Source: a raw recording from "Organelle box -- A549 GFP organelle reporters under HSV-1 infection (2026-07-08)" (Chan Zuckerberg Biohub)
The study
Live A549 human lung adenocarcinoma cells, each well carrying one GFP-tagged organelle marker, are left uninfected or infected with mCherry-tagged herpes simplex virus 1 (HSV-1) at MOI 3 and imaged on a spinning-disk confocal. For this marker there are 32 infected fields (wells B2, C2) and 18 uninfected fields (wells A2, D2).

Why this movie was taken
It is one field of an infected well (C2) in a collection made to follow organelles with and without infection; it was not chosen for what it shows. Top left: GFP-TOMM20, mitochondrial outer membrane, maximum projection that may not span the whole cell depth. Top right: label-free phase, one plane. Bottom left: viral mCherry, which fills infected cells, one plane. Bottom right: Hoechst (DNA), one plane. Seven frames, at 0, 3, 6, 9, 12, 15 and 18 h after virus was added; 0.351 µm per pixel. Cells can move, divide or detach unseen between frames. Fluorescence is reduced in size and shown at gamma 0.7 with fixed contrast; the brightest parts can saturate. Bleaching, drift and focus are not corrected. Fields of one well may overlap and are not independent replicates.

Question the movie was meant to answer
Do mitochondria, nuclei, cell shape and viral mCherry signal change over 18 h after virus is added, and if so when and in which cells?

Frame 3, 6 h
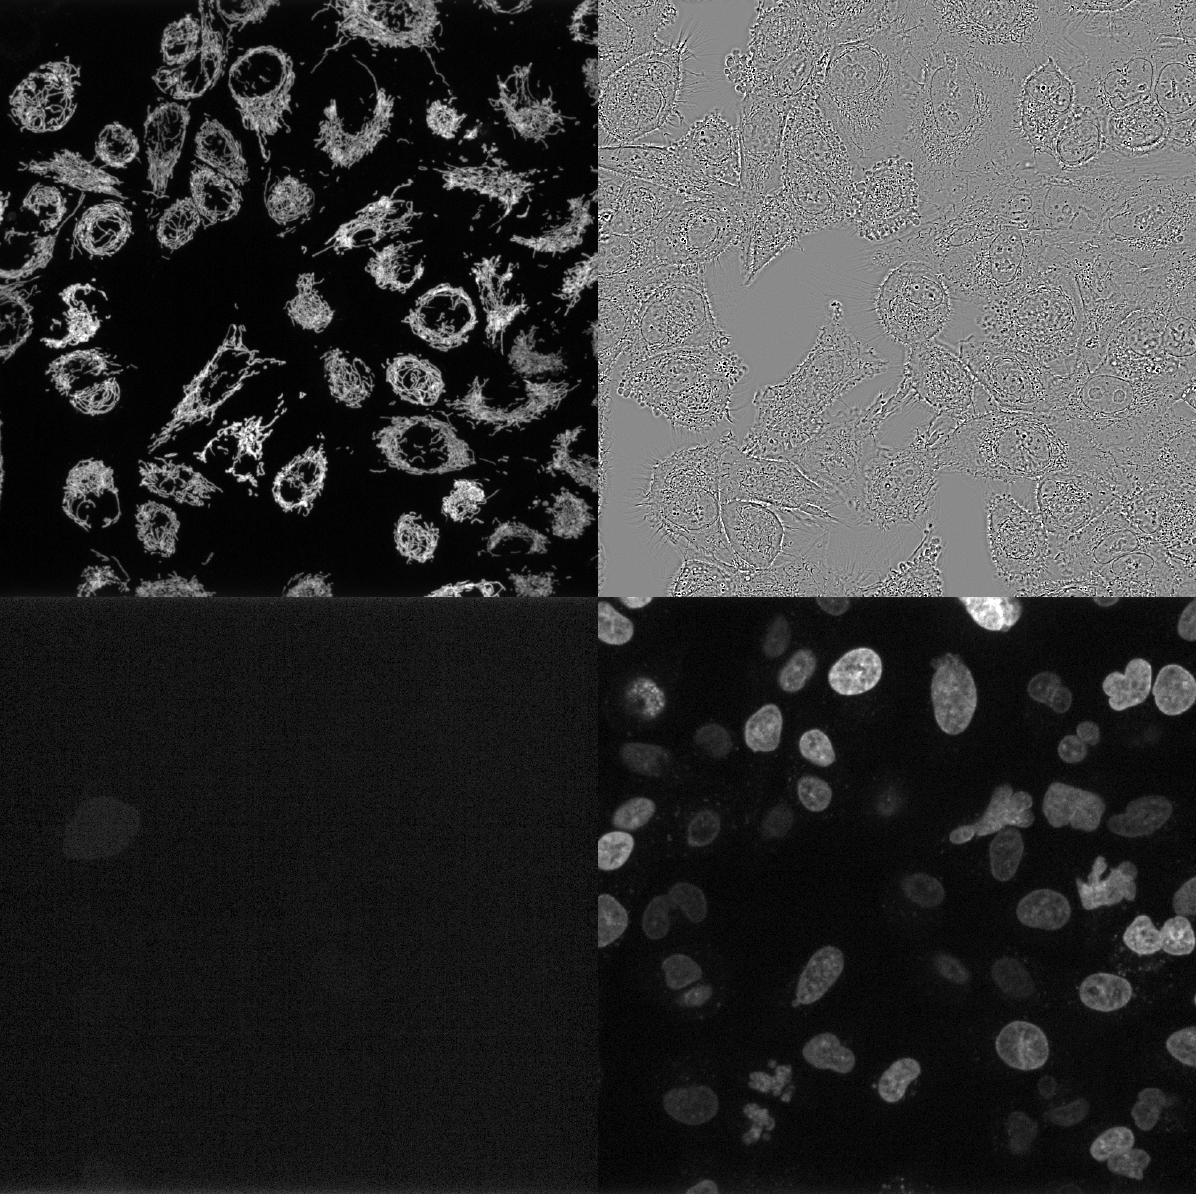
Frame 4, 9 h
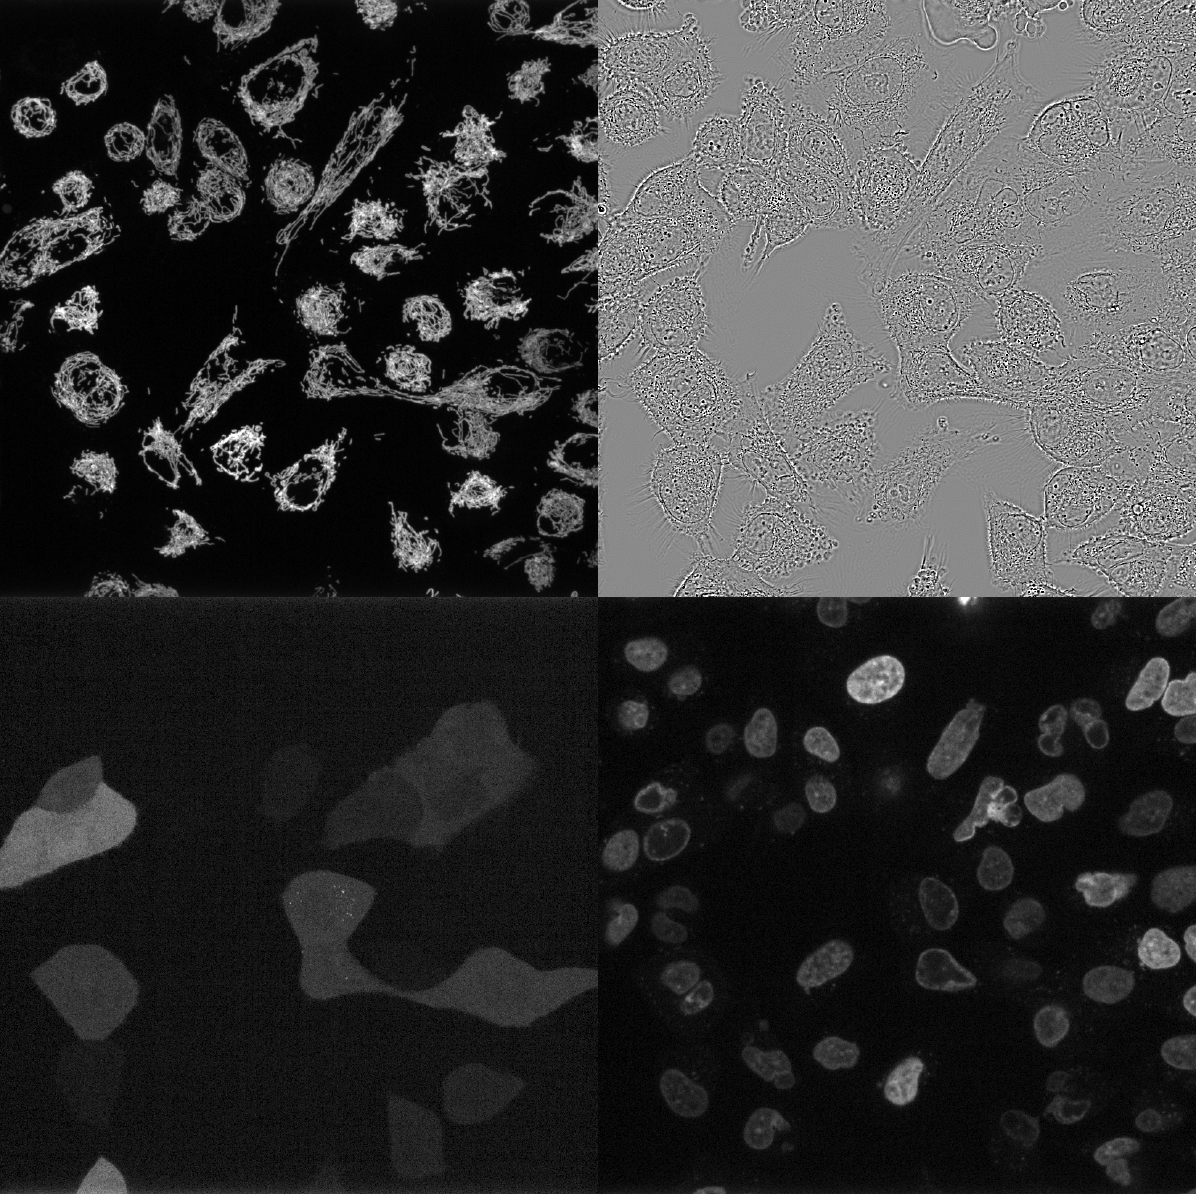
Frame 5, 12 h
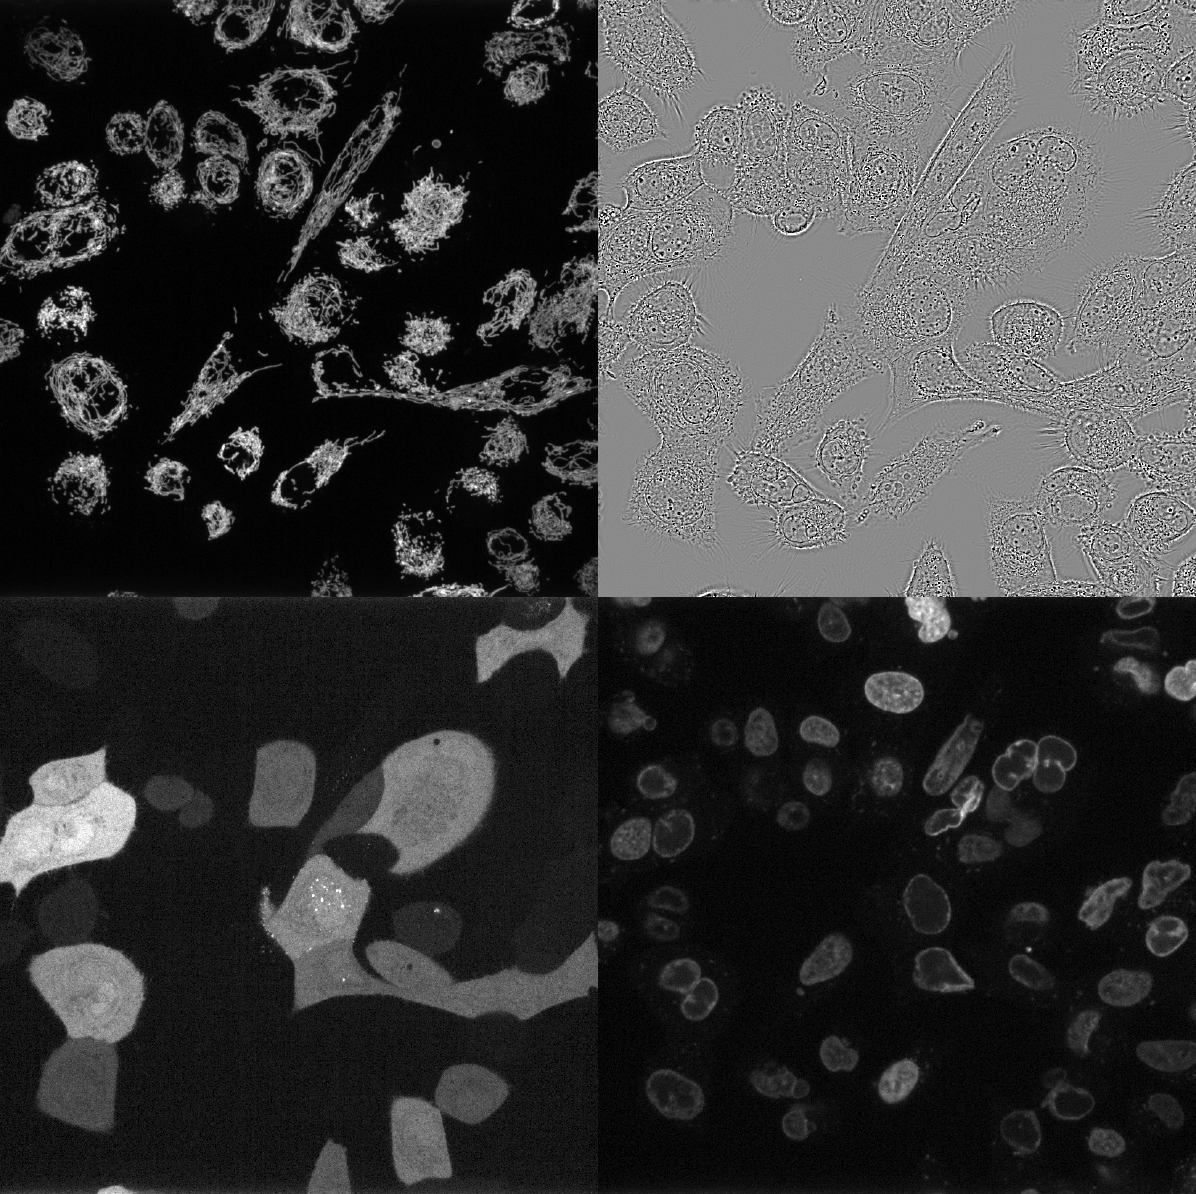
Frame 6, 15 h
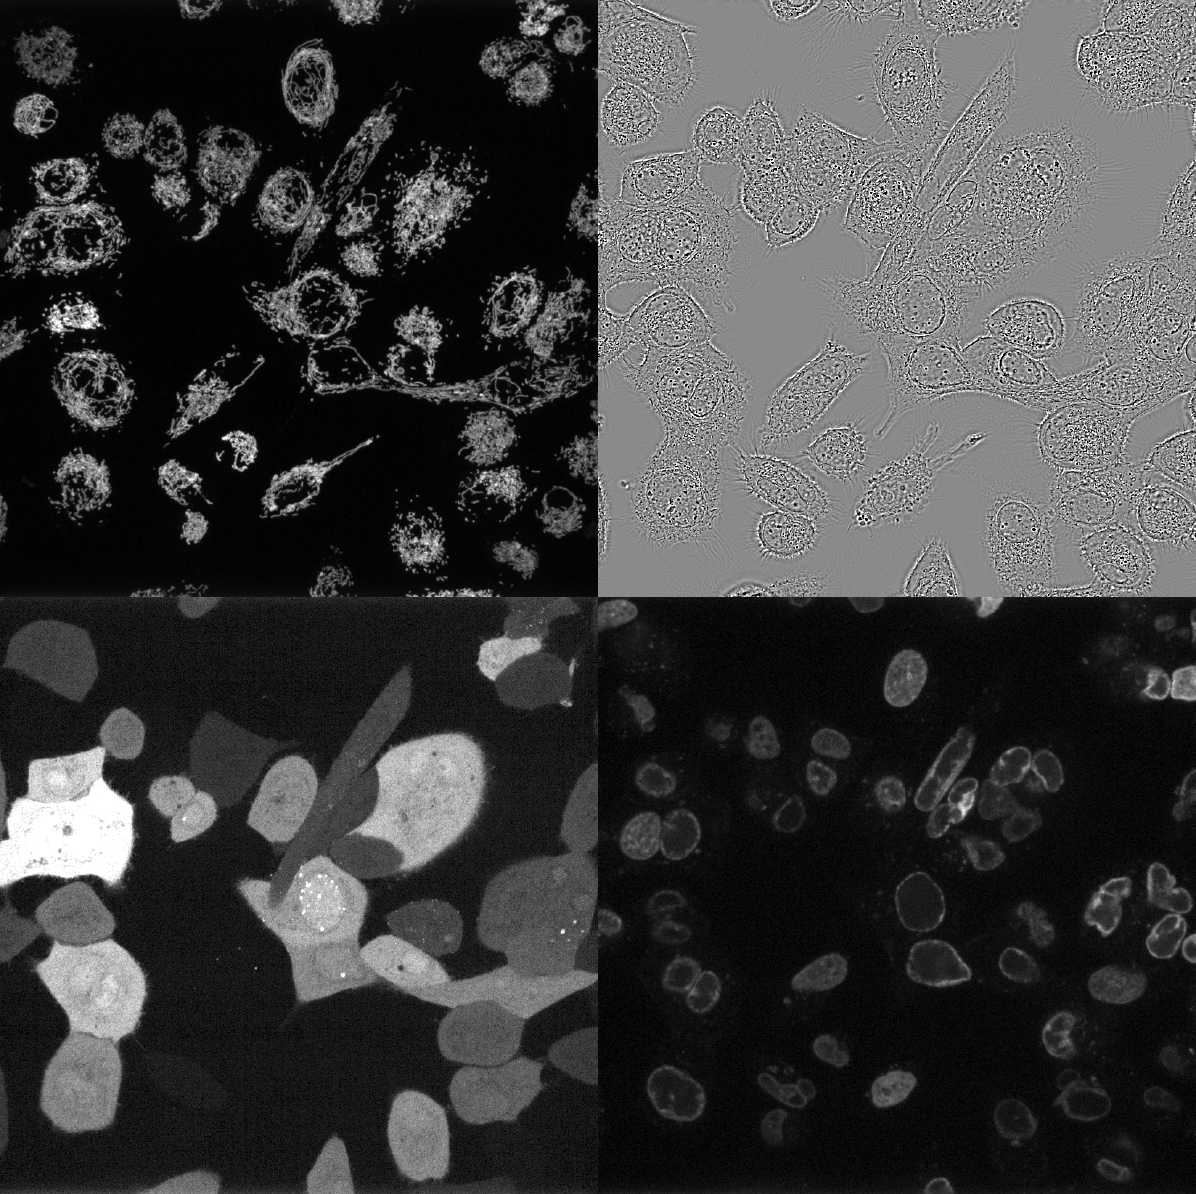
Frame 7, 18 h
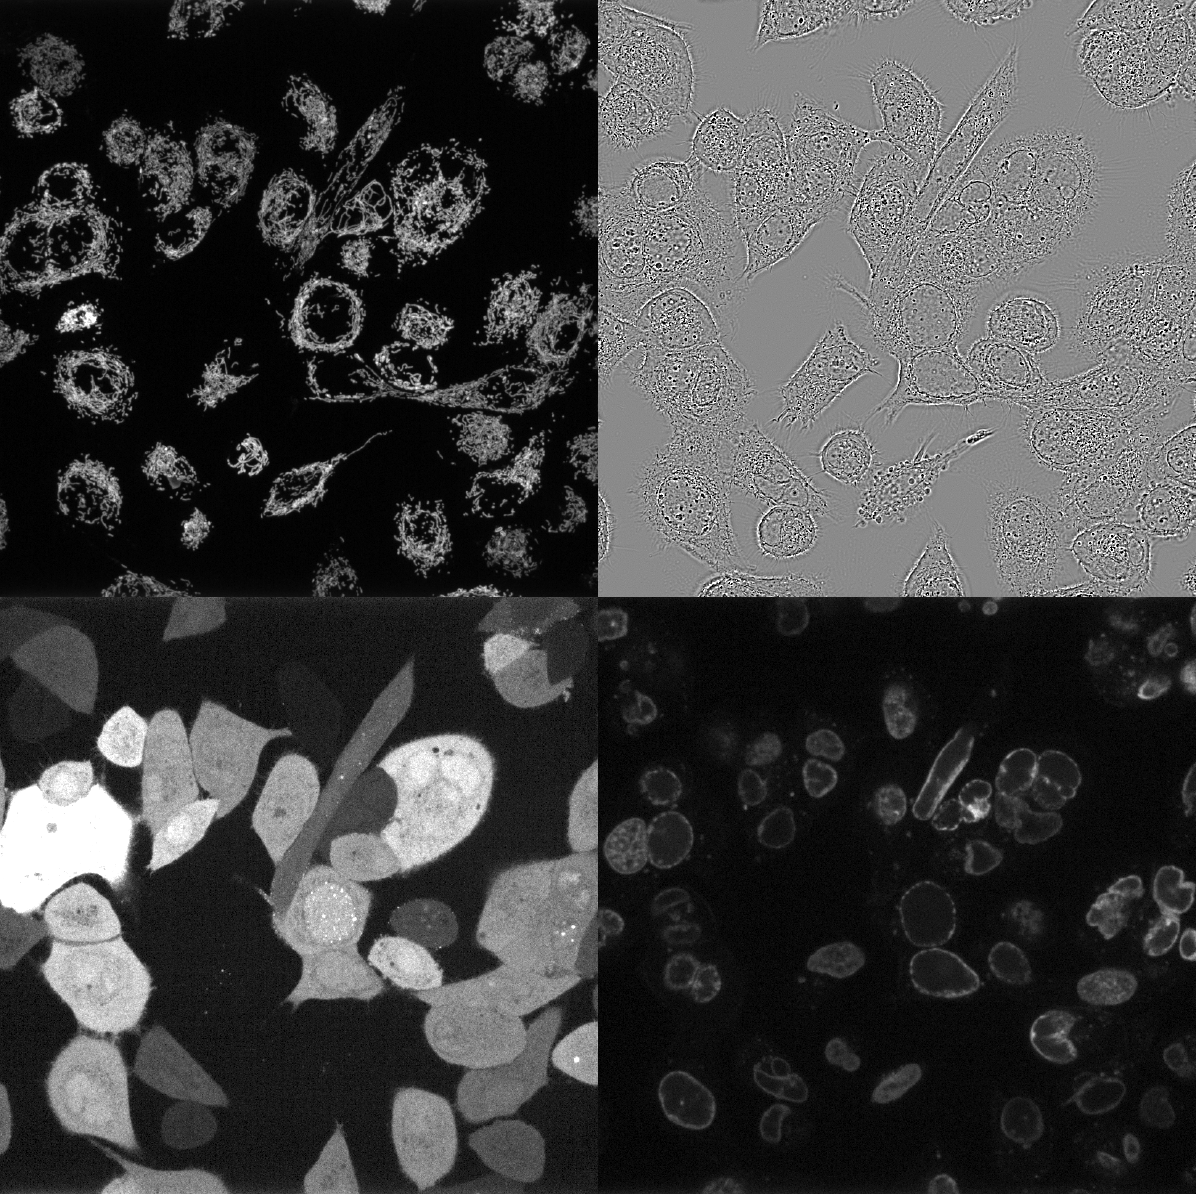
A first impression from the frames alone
Several cells may merge into one multinucleate expresser while a touching cell stays separate. At 9 h the mCherry here is a patchwork of dim, overlapping outlines. By 12 h it is one smooth oval of even intensity, and by 18 h it holds several rimmed nuclei pressed together. Per the notes, two of the nuclear groups were in separate rounded cells at 6 h. A dimmer crescent-shaped cell against its left flank keeps a sharp intensity step through 18 h, so simple contact or blur does not equalise the signal. HSV-1 usually causes little fusion unless the strain carries syncytial mutations, so limited fusion within a mostly non-fusing sheet would be unusual. Fusion is inferred; stacked cells or a polyploid A549 cell remain possible.

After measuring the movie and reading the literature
Herpes-infected lung cells probably fuse, sparing some neighbours
Between 6 and 12 hours after herpes virus was added, three separate lung cells appear to merge into one cell with several nuclei while two touching infected neighbours keep their own boundaries; similar mergers are clear in one of three other infected fields opened and weaker in the other two.

What cannot be tested here comes first: no membrane marker, photobleaching or virus sequence is available, so cytoplasmic continuity and a viral cause are inferred. What is seen is cells merging into shared outlines.

Herpes simplex virus 1 carries membrane-fusion proteins, yet infected cultured cells usually stay separate unless the virus has syncytial changes. In the main field, three bodies with their own nuclei and mitochondria at 3 h become one. By 9 h two nuclear pairs flank one mitochondrial cluster inside one rim; by 12 h the flat cell has joined, giving one outline with three nuclear groups. At 9 h viral mCherry is 60-66 units across the former boundaries without a step, while the same measure finds 61 to 41 at the crescent cell beside it. Two of two traced touching neighbours stay distinct; the crescent is still 112-131 against 471-759 at 18 h. The first reader's 'patchwork' is mainly the crescent and one nucleus low in mCherry. Later the body is not perfectly even (262-360 at 12 h, 600-867 at 18 h), but varies gradually, without a cell edge.

At 9 h the upper nuclei are rimmed and mCherry-rich (75-82), the lower unrimmed at 41. This fits mixing of cells at different stages; focus could contribute.

In B2 field 8, four of five traced cells join: three by 12 h, and a fourth that reads 28-33 at 15 h but is level with the body at 18 h, its nucleus inside. The fifth speaks for caution: it looked level at 15 h but has a clear boundary at 18 h. A second group there also merges. C2 field 15 and B2 field 5 give partial or two-nucleus cases. Of eight candidates picked by eye, three are clear, four partial and one rejected. Two uninfected fields show binucleate cells but no merger by eye, a weak negative without a fill. An automatic cluster count showed no difference but missed the visible case; a chance-match test was biased.

Could the imaging make this? GFP is a maximum projection, so pooled mitochondria alone could be overlap. mCherry and Hoechst are single planes: overlap in depth is less likely to fake a stepless pool, but a focus change could hide a boundary. Three-hour gaps leave identity inferred. I put fusion at 85% for this event.

The nearest paper I opened, PMC5962101, calls HSV-1 fusion rare and links it to gB, gK, UL20 or UL24 changes or to salubrinal. The record names no strain, so a mildly syncytial stock would explain everything. What remains new is small: live tracking in A549 with infected neighbours left out.

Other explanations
1. Overlap or contact of cells that happen to match (about 10%). For: it occurs - the fifth cell in B2 field 8 looks level at 15 h yet is bounded at 18 h, and the main-field pair at (560,300) keeps a contour. Against: in the main event no contour reappears at 12, 15 or 18 h, and mitochondria pool. In an edge-based test at 12 h, 1 of 76 adjacent region pairs matched within 10%, but that method merges matched cells by construction and includes some background regions, so it is not a valid chance rate.
2. One polyploid cell or failed division (about 3%). For: the uppermost cell has a bilobed or double nucleus at 0 h; uninfected fields have binucleate cells. Against: three bodies with own mitochondria at 3 h.
3. Lobed nuclei inflating the nuclear count: likely (about 60%) for the count of about 5, but does not explain three bodies becoming one (2% as a full explanation).
4. Fusion by incoming virions versus newly made viral proteins: not separable at 3 h spacing.
5. Syncytial change in the stock versus A549-permissive fusion by an ordinary strain: not separable; the record names no strain.

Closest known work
Nearest: PMC5962101 (opened at passages). It says cell fusion rarely occurs in HSV-1 infections, that gB, gK, UL20 or UL24 changes give syncytia, and that salubrinal makes wild-type strains fuse Vero cells to about 50%. It scored a measurable low fusion level in untreated infected cells as a control. Same: multinucleate infected cells by 12-18 h. Differs: fixed cells or flow cytometry; in the passages I read, no live tracking and no A549.
PMC13556964 (opened at passages): review; clinical isolates rarely syncytial, mutants easily isolated in vitro.
PMC6689178 (opened at passages): HSV-1 with an added GALV fusion glycoprotein, tested for fusion in lines including A549; foreign fusogen.
PMC7948757 (opened at passages): live HSV-1 reporter staging; no fusion passage found.
PMC10892784, PMC3131258, PMC5676043 (abstracts only): hyperfusogenic ANG; fusogenic HF; single-cell HSV-1 time-lapse.
Left as new: live tracking of small mergers in A549 with touching infected cells left out.

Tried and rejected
Automatic count of large nuclear clusters in six movies: 0-3 infected, 0-2 uninfected, so no difference shown. It missed the visible main merger in most frames, so it counts neither way.
Chance-match test: biased by construction, not used as a probability.
mCherry area before and after merging: failed at 9 h.
Main-field pair at (560,300): rejected, contour at 18 h.
C2 field 15 cell at (375,50): looks nearly level at 18 h but a dark line still separates it.
My first draft counted four cells merged at 12 h in B2 field 8; profiles showed one keeps a boundary, so this is now three at 12 h and a fourth by 18 h. That draft also said the crescent profiles crossed a second cell; the dips lie over the lower nuclei inside the body.
B2 field 5 gave mainly a two-nucleus case; binucleate cells also occur uninfected.
Could not be run: blinded count of all 32 and 18 fields, photobleaching, membrane stain, sequencing.

